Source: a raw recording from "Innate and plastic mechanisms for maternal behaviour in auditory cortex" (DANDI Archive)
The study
Mouse pups away from the nest emit ultrasonic distress calls, and virgin females can learn to retrieve them while co-housed with a mother and litter. The authors imaged calcium in excitatory or inhibitory neurons of the auditory cortex of female mice while playing pure tones, recorded pup calls, or calls made faster or slower.

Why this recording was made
It is one of many, here from virgin female NV32 (C57BL/6), tested for retrieval every 12 hours and imaged 48 h after she first retrieved pups. One grey panel shows in vivo two-photon imaging of a calcium indicator (type not recorded) in excitatory neurons; a cell brightens as calcium rises with firing. Pup calls were played, but sound times are not stored, so no change can be tied to a call. The clip is an excerpt (raw frames 390-623 of 1220, 3.9 frames per s, 0 to 59.14 s), with a 3-frame (0.8 s) running mean and slight smoothing that blur fast events. Contrast is fixed; motion and bleaching are not corrected. Scale is not recorded; the picture may be rotated or mirrored. It was not chosen for its content and may be uneventful.

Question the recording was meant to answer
Which excitatory neurons, if any, change their calcium signal during pup call playback after co-housing experience?

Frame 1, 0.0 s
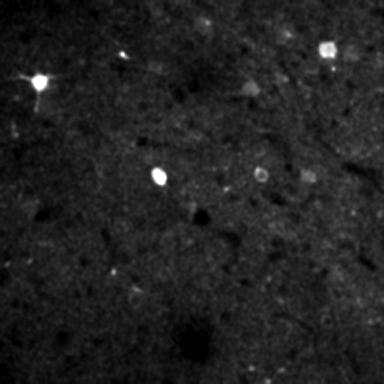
This is a living patch of auditory cortex, where excitatory neurons receive sound-driven input from the thalamus and from neighbouring neurons, while local inhibitory cells shape when they fire. Spikes open voltage-gated calcium channels, and the indicator reports the calcium that enters the soma, a slow readout of firing. The experiment asks which of these neurons change their calcium during pup calls, two days after this virgin female first retrieved; other work links such learning to altered inhibition and call responses in this cortex.

At the start, a few labelled somata stand out from a dim neuropil of fine axons and dendrites. One neuron extends several dendrites from a very bright soma, and another bright oval soma shows none in this plane. Both are clipped at the display maximum, so further rises could be hidden; they may be firing, but heavy indicator expression or poor health could look the same. A dimmer neuron forms a ring around a darker centre, as expected when the indicator stays out of the nucleus, and several fainter somata are probably quiet, weakly labelled or partly out of focus. Small bright spots are probably neurites crossing the plane, and the dark gaps probably vessels or unlabelled cell bodies. One frame cannot separate resting brightness from activity.

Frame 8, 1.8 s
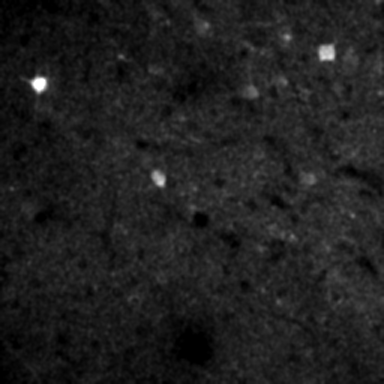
Several excitatory neurons are probably clearing calcium left from firing before the clip began, as pumps and exchangers empty their cytoplasm over a second or two. The ring-shaped neuron loses about two-thirds of its added brightness by 1.8 s, and the oval soma drops below display saturation after 0.5 s and keeps falling in place. A square-looking soma near the triangular one declines only slightly, so the cells clear at their own rates rather than dimming together. The multipolar soma stays clipped, which would hide a fall, but its dendrites dim, as expected if calcium is dropping there too.

The brain also nudges sideways near 1.0–1.3 s, by about a tenth of a soma width. The vessel-like gaps and small dark unlabelled bodies keep their pattern, so the tissue has not moved to a clearly different depth; a small depth change could still help the thin dendrites fade. The faint somata change little, and no neuron shows a convincing rise that would suggest a call response.

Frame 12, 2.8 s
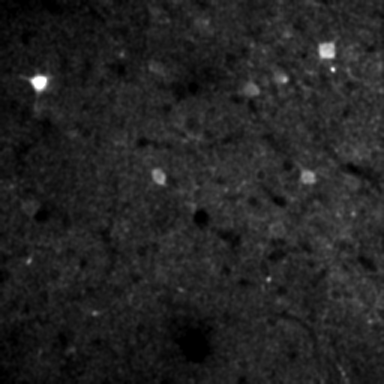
A first group of excitatory neurons and neurites probably starts firing within the same second. The faint soma beside the long dark gap, probably a vessel, rises from about 2.0 s and nearly doubles its displayed brightness by 2.8 s. From about 2.3 s a small compact body next to the triangular soma begins to brighten, several compact spots light, one of them beside the square soma, and the multipolar neuron regains parts of its dendrites, as a new load of calcium in that clipped cell would produce. Such close onsets suggest shared input, from sound or from a burst generated within the cortex.

The brain is settling back from its small sideways nudge, which could exaggerate thin neurites, but it would not double a soma while the dark gaps around it keep their pattern. Not every cell joins: the triangular soma stays about as bright, and the oval soma keeps dimming, consistent with further calcium clearance.

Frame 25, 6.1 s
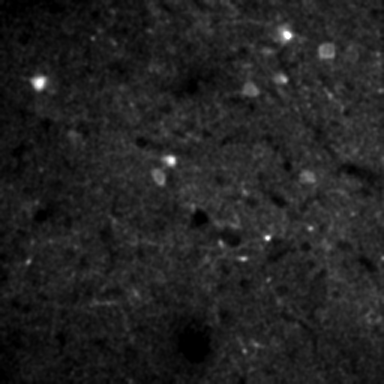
One small excitatory cell body or process, next to the triangular soma, completes a clear calcium transient. It brightens sharply by 3.3 s, peaks near 3.8 s and fades over about two seconds, as expected when calcium enters quickly during spikes and is then pumped out slowly. A short process lights and fades with it while the triangular neighbour stays steady. The square soma keeps losing brightness, by nearly half from 2.8 s, consistent with clearance after earlier firing.

A faint soma below the multipolar neuron peaks near 4.9 s and sinks back by 6.1 s, a second transient. From about 5 s a wider group joins: one compact body near the square soma, another beside the oval soma, and a cluster of neurite spots by the elongated dark gap all rise within about a second. These close onsets suggest common input, though several spots could belong to one cell. The dark gaps keep their pattern, so refocusing explains little of this. None can be tied to a call.

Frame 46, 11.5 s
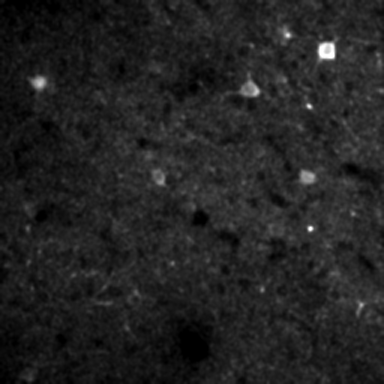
Several excitatory neurons probably fire close together at the end of this interval, the strongest candidate response so far. Between 10.8 and 11.5 s the square soma jumps from faint to near saturation, with a darker nucleus inside its ring of cytoplasm, as expected when spikes drive calcium into a cell whose indicator stays out of the nucleus. The soma by the long dark gap rises by about half, and by 11.5 s the triangular and multipolar somata have begun to brighten too. A branched neurite and several compact spots light slightly earlier, from about 10 s. Such near-coincidence suggests shared input, perhaps sound or an internally generated burst.

Refocusing explains it poorly, because the dark gaps keep their pattern and the square cell more than doubles in place while many neighbours stay unchanged.

Earlier, the compact body beside the oval soma peaks again near 7.2 s and is mostly faded by about 9 s, consistent with calcium clearance. The square and oval somata show small bumps at the same time, near 7.4 s.

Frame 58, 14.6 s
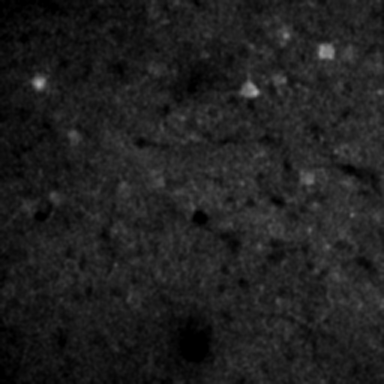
The neurons that fired together are now clearing calcium at their own rates. The square soma peaks at 12.0 s, then dims by about half over two seconds and is moderate by 14.6 s while keeping its outline and place, as expected when pumps and exchangers remove calcium and the indicator slowly unbinds it. The multipolar soma joined the event, peaking near 12.3 s after its earlier decline and falling again within about a second. The triangular soma also peaks near 12.0 s and fades more slowly, and the soma by the long dark gap is already falling from 11.5 s. These different peaks and decays fit separate firing histories better than one shared brightness change.

The faint soma below the multipolar neuron fires again, peaking near 12.8 s after the shared event and fading over about a second. The compact spots and branched neurite vanish as the somata dim, as expected if dendrites or axons are clearing calcium too. The dark gaps hold their pattern throughout.

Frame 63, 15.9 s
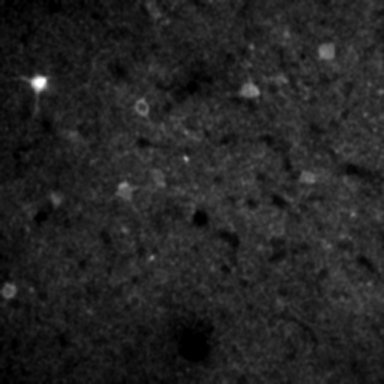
A new set of excitatory neurons probably fires within about a second. The multipolar neuron brightens from 15.1 s, reaches saturation by 15.9 s and relights two dendrites, as expected when spikes add calcium to soma and dendrites together. A ring-shaped neuron, well away from the one seen at the start and therefore a different cell, emerges at 15.6 s, and a rounded soma at the field edge appears by 15.9 s. A star-shaped soma brightens from about 14.5 s and shows short processes by 15.4 s, and its oval neighbour has a small bump at 15.6 s. Many neurite spots light in the same half second, so shared input is likely, from sound or an internal burst.

The brain makes another small sideways nudge just before, as it did before the shared event at 2.0–2.8 s; movement of the animal and cortical activity may go together, but the dark gaps keep their pattern, so refocusing is a weak rival. The square and triangular somata dim further, consistent with late clearance.

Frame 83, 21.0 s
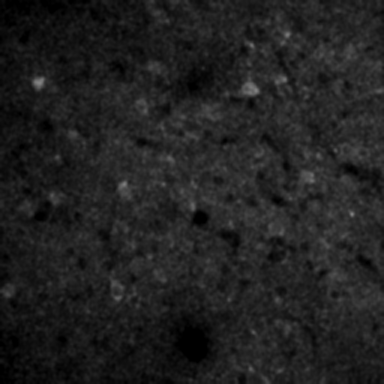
Two excitatory neurons complete strong transients, one of them twice. The ring-shaped neuron flares to near saturation at 16.6 s, and a process at its lower end lights with it, as expected if spikes admit calcium into soma and dendrite. By 17.7 s it has dimmed and the process has mostly faded, consistent with calcium clearance. The edge neuron peaks first near 16.4 s, falls by about half by 17.4 s, then rises to a larger peak at 18.4 s and fades over the next second, the signature of two bursts. This separate timing, with the triangular soma roughly steady, argues against one shared brightness change, though neither cell can be tied to a call.

Smaller transients follow: the star-shaped soma rises again near 18.7 s with a process, the soma below the multipolar neuron peaks near 19.7 s, and a new small ring-shaped soma appears by 20.2 s. The square soma reaches its floor near 19–20 s and the multipolar soma declines without its dendrites, as both clear calcium. The vessels keep their pattern.

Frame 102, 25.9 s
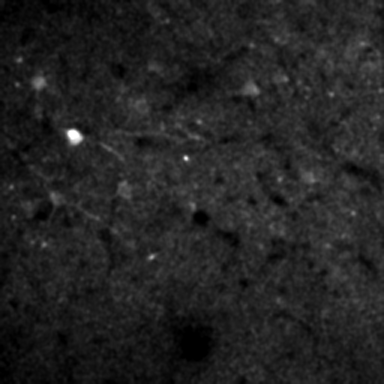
The excitatory neurons show only small transients until about 24.3 s, and then the soma below the multipolar neuron fires strongly. It rises from 24.6 s, is bright by 25.1 s and clipped by 25.9 s, as a train of spikes adding calcium would produce, and a nearby process, probably its dendrite, lights with it. This is the cell whose weaker transients came near 4.9, 12.8 and 19.7 s, so it had been visible in place all along and has not slid into view.

Other cells join more weakly. The multipolar neuron gains by about half at 25.1 s, the earlier ring-shaped neuron brightens a little by 25.9 s, and several compact spots flash, one brightening almost in step with the surging soma. A soma beside a dark gap, probably a vessel, rises modestly and gains thin processes, as expected if its dendrites are filling with calcium. The triangular soma does not rise, so any shared input reaches only some cells. The dark gaps keep their pattern.

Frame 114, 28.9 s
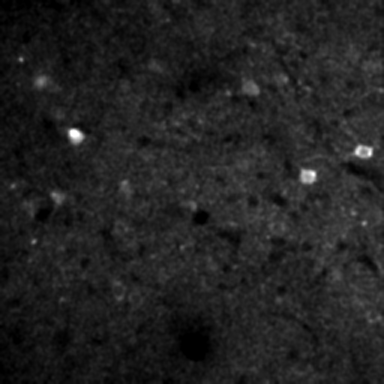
Two neighbouring excitatory neurons fire together at the end of this interval, the closest match of two somata so far. One is the faint soma near the long dark gap that rose at 2.0–2.8 and 11.5 s, here called the gap cell; the other, its partner at the very edge of that gap, had been nearly invisible. Both leave baseline after 28.4 s, and by 28.9 s both are bright around dimmer centres, as expected when spikes raise calcium in cytoplasm while the indicator stays out of the nucleus. A thin process between them, probably the partner's dendrite, lights at the same time.

The tissue is almost still here and the dark gaps do not change, so refocusing is very unlikely. The shared onset suggests common input, from sound or a spontaneous burst, but most other somata do not join.

Earlier, the star-shaped soma near 26.4 s and a compact spot near 26.9 s brighten and fade within seconds, consistent with brief calcium rises in soma and neurite. The surging soma stays clipped to about 28.4 s and then dims slightly, so prolonged firing or slow clearance are both possible.

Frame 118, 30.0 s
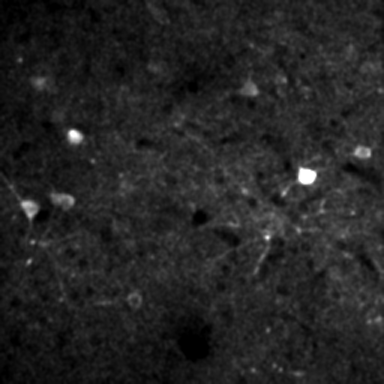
The two neurons that lit together now follow separate courses, while activity spreads to several neighbours. The gap cell is clipped by 29.2 s and stays so, probably through continued spiking or slow indicator unbinding, and a short process, probably its dendrite, brightens with it. Its partner peaks near 29.2 s and dims by 30.0 s while keeping its ring, consistent with calcium clearance, and the thin process between them fades with it.

From 29.4 s two somata flanking a distant vessel-like gap brighten with fine processes; one reaches about three times its resting brightness by 30.0 s, as a burst of spikes would do. Below the gap cell, thin branches light in turn and converge on a hazy patch. They are probably the dendrites of a neuron whose soma lies just above or below the imaged plane, filling with calcium. The dark gaps between these branches keep their places, so an arbor sliding into focus is unlikely. The triangular soma stays level, so this is a strong but partial recruitment, from sound or from within the cortex.

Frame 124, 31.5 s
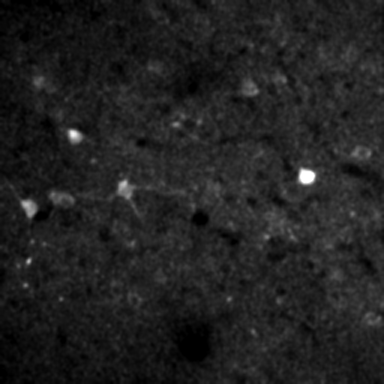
The star-shaped neuron, faintly visible since about 14.5 s, now fires more strongly. Its soma is at rest at 30.7 s, then about doubles by 31.5 s, and thin dendrites light with it, as expected when spikes admit calcium into soma and dendrites together. It is not a cell arriving from another depth, because it stays in place among unchanged dark gaps.

The earlier responders clear calcium at the same time. The two somata beside the vessel-like gap peak near 30.2–30.5 s and then dim, losing most of their processes. The branches below the gap cell peak near 30.2–30.5 s and break up by about 31.0 s, with the brightest spot at their hub fading last; thin branches may empty faster than a thick one because they have more membrane for their volume.

The gap cell stays clipped but loses its short process, so a decline could be starting behind the saturation. Its partner fades to a faint ring through continued clearance, and the soma below the multipolar neuron also begins to dim.

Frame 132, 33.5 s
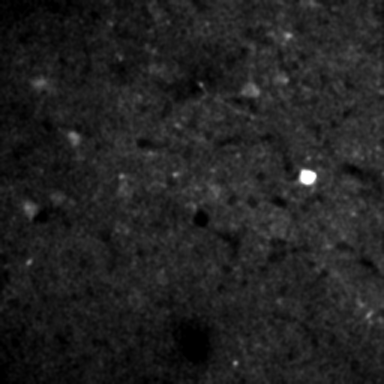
Most of the neurons that lit since 28.4 s are now clearing calcium, and the gap cell is the exception. The star-shaped neuron loses its dendrites by about 32.3 s and is near its resting brightness by 33.3 s. The somata beside the vessel-like gap fade too, and the soma below the multipolar neuron, bright since 25 s, falls by more than half in two seconds, with its outline still in place. The partner of the gap cell sinks to its floor by 32.8 s. These decays run at different rates among unchanged dark gaps, as expected when each cell empties after its own last spikes.

New activity is small. A thin process lights below the triangular soma from about 32.3 s, and a compact body near the square soma has a modest transient near 33.0 s, while the triangular soma barely changes.

The gap cell dips just below saturation between 31.7 and 32.8 s, then clips again. It was faint before 28.4 s, so repeated spiking probably sustains its calcium, although slow indicator unbinding could stretch each burst.

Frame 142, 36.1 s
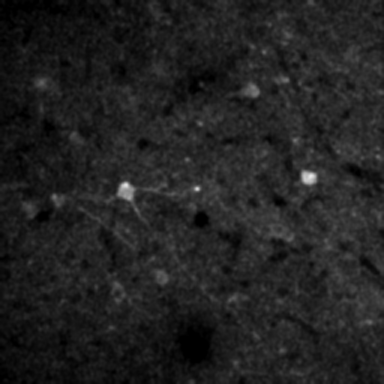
The star-shaped neuron fires again, more strongly than at 31.5 s. Its soma is at its faint resting level until 35.6 s, then about triples by 36.1 s, and the same thin dendrites seen at 31.5 s light with it, as spikes carrying calcium into soma and dendrites would produce. A soma beside the vessel-like gap and its oblique process brighten at the same time, and two small ring-shaped somata do so weakly, so some input may be shared.

A compact spot beside the round dark gap has its own transient first. It appears by 34.8 s, peaks at 35.3 s with a curved process, and is already fading as the star-shaped soma rises. It is probably a separate neurite, although a local calcium event in one branch of that cell could also lead the soma.

The gap cell drops below saturation after 34.8 s and dims in place, which fits calcium clearance after some six seconds of high calcium and makes a constant heavy label unlikely. The soma below the multipolar neuron fades towards rest. The triangular soma stays level, so no field-wide response appears.

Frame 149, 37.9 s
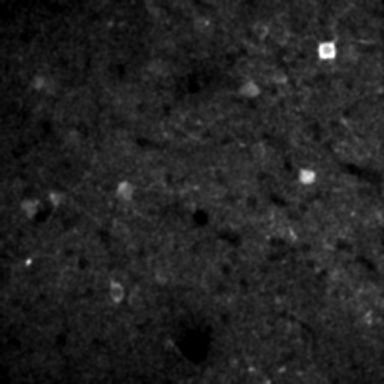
The square soma, beyond the triangular one, starts a second strong calcium transient. It had sunk into the background after its burst at 11–12 s, is a faint ring by 37.4 s and is clipped at its rim by 37.9 s around a dimmer centre, as expected when spikes raise cytoplasmic calcium and the nucleus holds little indicator. It brightens in exactly its earlier place, so this is a returning neuron rather than a new one. The running mean would turn an abrupt onset into just such a ramp.

The star-shaped neuron peaks at 36.4 s, then dims steadily and loses its dendrites, consistent with calcium clearance. A soma beside the vessel-like gap and its oblique process fade likewise. A small ring-shaped soma brightens and a compact spot below the vessel-side somata rises from about 36.6 s.

The gap cell, which had been dimming, turns slightly upward in the last half second, so a little of the input may be shared, but the triangular soma does not rise. The dark gaps keep their pattern, so refocusing contributes little.

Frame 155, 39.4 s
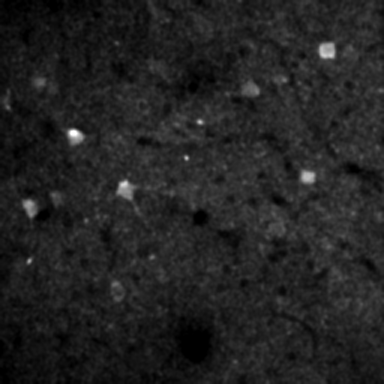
A group of excitatory neurons probably fires within about half a second, just after the square cell. The soma below the multipolar neuron rises from about 38.4 s and clips by 39.4 s, its second strong event. One of the somata beside the vessel-like gap roughly doubles from about 38.4 s, with fine processes, and the star-shaped neuron brightens from about 38.7–38.9 s and regains its dendrites. Compact spots light in the same second, one of them the spot that flashed with the soma below the multipolar neuron at 25–26 s, so it may be a neurite of that cell or of a partner. These close onsets suggest shared input, from sound or from within the cortex.

The square soma peaks near 38.1 s, then falls to an even, moderate grey by 39.4 s, consistent with calcium clearance after its burst. The gap cell dims as well after a small bump at 38.1 s. The triangular soma barely changes, so the recruitment is partial, and the dark gaps keep their pattern, so drift in depth explains little of it.

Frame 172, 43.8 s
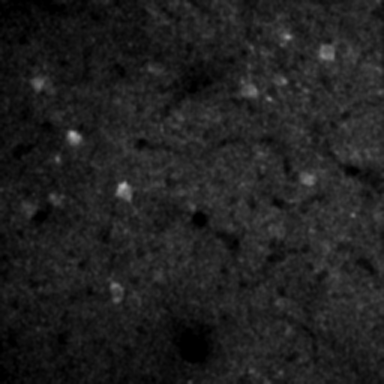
A small ring-shaped excitatory neuron near the large dark gap has a calcium transient. It begins rising near 40.4 s, brightens through 41.0 and 41.5 s to a peak near 42.2–42.5 s, and falls mostly after 43.0 s. Its cytoplasm brightens around a dimmer centre, and a short process at its upper end, probably a dendrite, brightens and fades with it. The rise of about two seconds fits repeated spikes better than one brief burst blurred by averaging.

Three other neurons have a smaller transient together: the star-shaped soma, the soma below the multipolar neuron and the multipolar neuron all rise from about 42 s, peak near 43.0–43.3 s and dim by 43.8 s or soon after. Their shared timing while the ring-shaped cell is falling suggests common input to part of the network, from sound or within the cortex.

The square soma and the gap cell fade further over several seconds, consistent with slow calcium clearance. The triangular soma stays nearly steady and the dark gaps hold their pattern, so neither a field-wide response nor a depth shift is needed.

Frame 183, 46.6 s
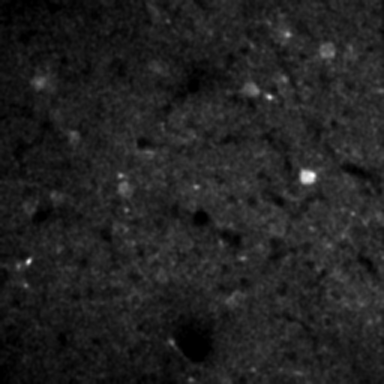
The gap cell fires again and refills with calcium. Its soma is close to its resting brightness at 44.3 s, begins rising by 44.8–45.1 s, has about doubled by 45.6 s and is mostly clipped at 46.6 s. It keeps its place and outline, and a climb longer than the running mean would create suggests repeated spikes. The square soma has only a brief bump at 44.3 s and the triangular soma stays steady, so the rise is not shared field-wide.

Smaller units act around the same time. The spot beside the round dark gap, with its curved process, repeats the transient it had at 35.3 s, peaking near 45.1 s, as a neurite that fires again would do. A compact body near the square soma peaks near 44.8 s, and a spot below the vessel-side somata climbs through the end.

The soma below the multipolar neuron is faint by 45.1 s and the small ring-shaped cell by 44.8 s, and the star-shaped soma fades after 45.6 s, consistent with calcium clearance. The dark gaps keep their pattern, so refocusing is a weak rival.

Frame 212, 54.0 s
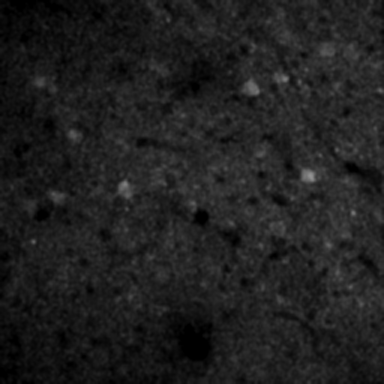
The gap cell stays loaded with calcium for about three more seconds and then clears it. Its soma is at or near clipping from about 47.1 to 50.2 s, then dims smoothly to moderate grey by 54.0 s without changing place or outline, as expected when spiking stops and calcium is pumped out.

The star-shaped neuron follows its own course: it sinks to a faint patch by 47.9 s, stays there past 50 s, then fires again, with soma and the same short dendrites bright near 52.5 s before dimming. Because the vessels and dark unlabelled bodies keep their pattern throughout, its absence while the gap cell was bright reflects different firing, not different focus.

Beside the elongated gap below the round one, a curved neurite with a bright spot lights near 47.6 s and fades by about 51 s. The spot beside the round gap fires a third time, peaking near 49 s. Both are probably neurites carrying brief calcium rises of cells outside the plane, or distant parts of cells within it. The triangular soma stays level, so no shared response stands out.

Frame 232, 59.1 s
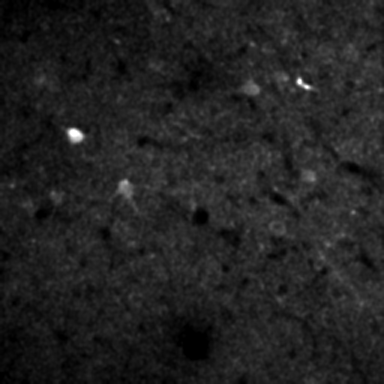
The soma below the multipolar neuron fires strongly again. It is at rest until about 55.6 s, brighter at 55.8 s and clipped from 56.6 s, and stays at or near clipping to the end, as sustained spiking or slow clearance after a burst would produce. The thin neurite beside it that lit with its surge at 25 s shows again from 55.8 to 57.3 s, and so does the compact spot that rose with it then and at 39 s, which strengthens the view that these neurites belong to it or to a partner.

Beyond the triangular soma, a bent neurite follows a similar course, faint at 55.8 s, bright by 56.6 s and thinner after 57.3 s. It is probably a dendrite filling with calcium, and its shared onset with this soma hints at common input.

The star-shaped neuron, at rest by 55.8 s, starts another transient at 58.4 s and shows its dendrites at 59.1 s. The gap cell reaches its resting brightness and the triangular soma barely changes. The dark gaps keep their pattern, no field-wide response appears, and nothing can be tied to a call.

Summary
Excitatory neurons in auditory cortex fire when thalamic and local cortical excitation outweighs inhibition. Spikes admit calcium within milliseconds and clearance takes seconds, so the somata report firing slowly. Here a sparse, changing set of cells lit up, most rising within about a second and fading over one to several. The square soma fired at 11.0–12.0 s and again from 37.1 s. The gap cell and its partner lit together after 28.4 s, then diverged; the gap cell stayed at or near clipping to about 34.8 s, refilled at 45–47 s and was back at rest by 59.1 s. The soma below the multipolar neuron surged at 25, 39 and 56 s, and the star-shaped neuron fired repeatedly, its dendrites lighting with its soma. The triangular soma changed little after its rise near 12.0 s.

Firing explains these changes better than movement in depth. The vessels and small dark unlabelled bodies kept their pattern throughout, sideways movement stayed near a tenth of a soma width, and neighbouring cells rose and fell on separate schedules. A small, slow drift remains possible, because the star-shaped soma's resting signal appeared only after about 13 s and some early cells ended dimmer, but it cannot make the separate, repeated transients. The oval soma of 0.0 s and the soma clipped at 59.1 s are different cells, and so are the multipolar and star-shaped neurons.

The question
The movie answers this partly: it shows which excitatory neurons change their signal, but not which respond to pup calls. The strongest changers are the gap cell, the square soma, the soma below the multipolar neuron and the star-shaped neuron, with one or two large transients in the gap cell's partner, the ring-shaped neuron, the edge neuron and a vessel-side soma. Onsets cluster more than independent firing would predict, for example near 2.5, 5, 11, 15.5, 25, 29 and 38 s: the busiest 0.75 s holds 10 onsets, against a chance limit of about 8. Sound could cause such clusters, but so could internally generated bursts or arousal with movement. Without sound times these cannot be separated, and one session cannot show an effect of experience. In a recording of the same field a day earlier, the multipolar neuron, the square soma and the soma below the multipolar neuron also flared, so these cells are active across sessions.

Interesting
1. The gap cell stayed near or above the display limit for about six seconds, then for about three. In mice trained on a sound, about 5% of upper-layer neurons in this cortex answer it with prolonged high-rate bursts (PMC7459331), so sustained firing is plausible; persistent network activity or slow indicator unbinding are rivals. I am confident of the rises, less of continuous firing. Unclipped imaging with aligned sound times and cell-attached recording would test it.

2. At 29.5–30.7 s, fine branches converged on a hazy patch below the gap cell, with no bright soma in that plane. They are probably dendrites of a neuron just out of plane carrying a calcium event, because the dark gaps between them did not move. My confidence is moderate. Fast volumetric imaging with a calcium-insensitive red marker would decide.

3. One compact spot rose almost in step with the soma below the multipolar neuron at 25, 39 and 56 s (correlation of their rises 0.61, against about 0.19 by chance), though it also lit without a large rise in that soma near 16 s. It could be a branch of that cell or a neurite of a partner sharing its input. Confidence is moderate for the link and low for its cause; tracing the branch in a z-stack would test it.

